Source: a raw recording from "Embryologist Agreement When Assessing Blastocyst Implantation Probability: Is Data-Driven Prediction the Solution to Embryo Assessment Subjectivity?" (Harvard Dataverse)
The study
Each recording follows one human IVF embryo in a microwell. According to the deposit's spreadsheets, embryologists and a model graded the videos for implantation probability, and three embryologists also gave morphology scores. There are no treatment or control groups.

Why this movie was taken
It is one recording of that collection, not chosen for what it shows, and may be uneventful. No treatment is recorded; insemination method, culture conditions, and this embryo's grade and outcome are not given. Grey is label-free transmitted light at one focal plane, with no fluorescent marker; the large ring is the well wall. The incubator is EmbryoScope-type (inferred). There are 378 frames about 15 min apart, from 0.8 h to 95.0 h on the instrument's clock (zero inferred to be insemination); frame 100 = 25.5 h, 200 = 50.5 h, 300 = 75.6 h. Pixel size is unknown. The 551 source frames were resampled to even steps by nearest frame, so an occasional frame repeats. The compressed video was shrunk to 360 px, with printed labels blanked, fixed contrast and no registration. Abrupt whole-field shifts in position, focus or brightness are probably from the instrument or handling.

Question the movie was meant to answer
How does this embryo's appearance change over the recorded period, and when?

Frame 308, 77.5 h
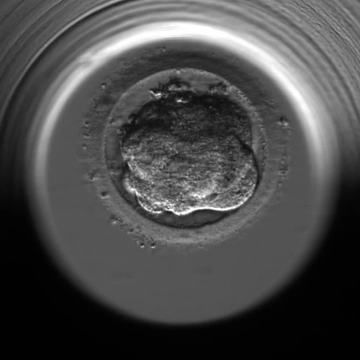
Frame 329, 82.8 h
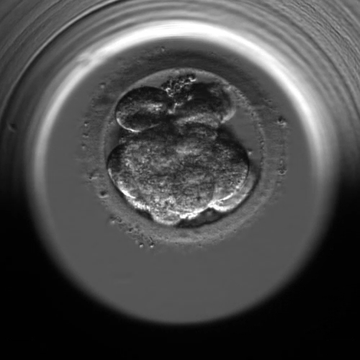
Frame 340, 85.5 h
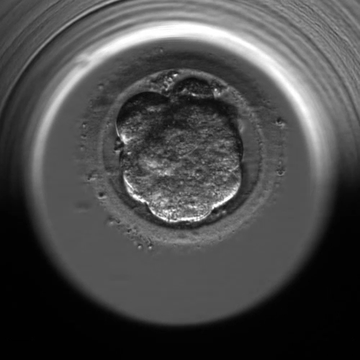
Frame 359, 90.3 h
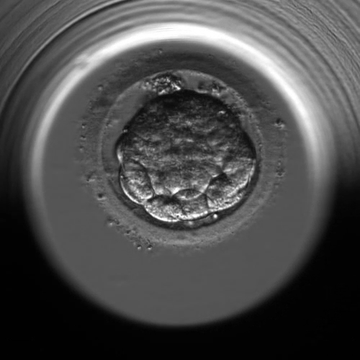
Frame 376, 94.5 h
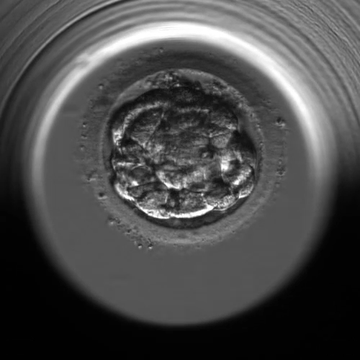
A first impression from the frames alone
Compaction becomes nearly complete, reverses in a few edge cells, then completes again. Seen: a nearly compacted mass at 77.5 h gives way to separate lobes and a smooth wedge cell by 81.5-82.8 h, then becomes one mass again by about 87 h. Throughout, a large core stays cohesive, so adhesion fails locally, not globally. Known from the work cited in the notes: loosening and recompaction is common in human morulae and mostly not linked to division. Inference: either edge cells round up in mitosis, or a few cells have weaker adhesion or cortical tension than the core and are recaptured later. That no loosened cell stays visibly excluded makes it a useful case of reversible loosening.

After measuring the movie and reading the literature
A tightening embryo briefly loosens, then tightens again
Around day 3.5, this human embryo's cells had nearly merged into one smooth ball, several bulged out again for a few hours, and the ball then re-formed before fluid spaces appeared; a published series reports loosening and re-tightening in about 60% of human embryos at this stage.

What could not be tested comes first: these images carry no marker of division, adhesion or tension and only one focal plane, so the cause of the event is open.

What is seen: at about 77.5 h this embryo was a nearly smooth morula. Over the next five hours its surface broke into lobes, and by about 87 h it was smooth again; fluid spaces appeared by 93-95 h. Hand-traced outlines give a solidity of 0.974 at frame 308, 0.900 at 329 and 0.978 at 346, against about 0.005 of tracing jitter, from one unblinded rater and nine frames. The field was steady, with no brightness or focus jump. Resampling, compression and shrinking could not produce a dip lasting some 20 frames, but a single focal plane could exaggerate it: the traced section area rose by up to 8%.

The details need correcting. The lower-right wedge cell was already bounded by a line at 312-318; a notch formed beside it at 319-321. The upper-left lobe came out within one 15-minute step (324-325), the upper-right at 328-329, and a lower bulge was clearest at 329-337. The core held together but showed cell outlines at 326-331. The wedge was overlapped at 328-331 and a smooth crescent is outside the mass again at 348-353, so recapture of every cell is not shown.

It repeats by eye in 2 of 3 other movies: OPHM_1488 and BVHL_980 loosen after compacting and tighten again; IHGN_482 is an equivocal negative. No rate is claimed for the other 139 recordings.

On cause I only lean. Division was resolved in 0 of 4 bulges here and seen in 1 of 3 loosening embryos (BVHL_980), and the published share is 28.5%. The upper-left lobe stays out about four hours. I put loosening without division at about 45% and division at about 40%, the latter kept high by sudden sequential bulges 12-17 h after the previous round. Divisions inside a compact morula are hard to see at this resolution, so not seeing them is weak evidence.

None of this is new. Hur et al. 2023 (PMC9883889) define decompaction and recompaction in these terms and find it in 168 of 281 human morulae, calling the cause unclear. What is left here is the lobe order and outline curve of one embryo. The record does not mention it, and the source paper could not be found. Focal stacks with a chromatin label would decide the cause.

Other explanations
1. Edge cells rounding up in division, about 40%: for and against as above; untestable here without chromatin, daughters or a cell count.
2. Loss of adhesion or cortical tension without division, about 45%: for, long-lasting lobes, 0 of 4 bulges with a resolved division, and the published minority linked to division; against, nothing here measures adhesion or tension, and the sudden sequential bulges fit division too.
3. Movement in depth or rolling of the mass as a main contributor, about 10-15%: for, a single focal plane, section area up to 8% higher, the wedge turning smooth, being overlapped at 328-331, and a smooth crescent at 348-353; against, new clefts indent the outline on several sides and solidity falls from 0.974 to 0.900, which rolling of a near-smooth ball would not readily give. It probably explains part of the wedge's appearance. The focal stacks that would refute the finding are not available.
4. Field jump, focus jump, or repeated or spliced frames: below 2%.
5. Lasting extrusion of the wedge cell as an added event, about 10%: its fate after 331 is unclear; no large excluded cell is seen at 360-378.

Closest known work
Nearest: PMC9883889 (opened; Hur et al. 2023). Same: EmbryoScope time-lapse every 15 min, decompaction defined as independent blastomeres seen after an earlier compaction, recompaction as their reintegration; 59.8% of 281 morulae, 82.2% of those with one episode, 28.5% associated with division; authors call the cause unclear. Differs: 5-7 focal planes and a cohort, with no per-lobe order or outline curve in the passages read. Left as new here: only the lobe order and outline curve of one embryo, which is detail, not a finding.
PMC11232294 (opened): review of exclusion, extrusion and compaction timing; the passages read do not describe recompaction.
PMC10772106 (keyword passages only): full and partial compaction and ploidy; no decompaction hit.
PMC13124717 (keyword passages only): compaction pattern and live birth; no decompaction hit.
PMC7618924 (not opened; abstract): live chromosome imaging in late preimplantation human embryos, a possible way to test division.

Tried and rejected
Texture-threshold segmentation failed three times: it swallowed the perivitelline space or zona, or dropped the shadowed top; none of those areas or solidities is used. Fixed-window fine texture as a focus test of the wedge was not clean: the decline is gradual, later values are contaminated by moving edges, and the core also declines. Frame-to-frame change does not single out the event. Enlarged lobes were searched for cleavage or nuclear signs: 0 of 4 resolved; a dark bar in the wedge at 323 and a bright band across the upper-left lobe from 325 are ambiguous. The earlier 8-cell round, where extra cells are plainly seen, is the comparison, but those cells are larger and uncompacted, so missing a division in the morula is not strong evidence against one. Cell count before and after could not be made at one focal plane. Searches for tension mapping in human compaction returned nothing relevant. Withdrawn from the first draft: division as the favoured cause at 50%, and outline area 'changed little'.

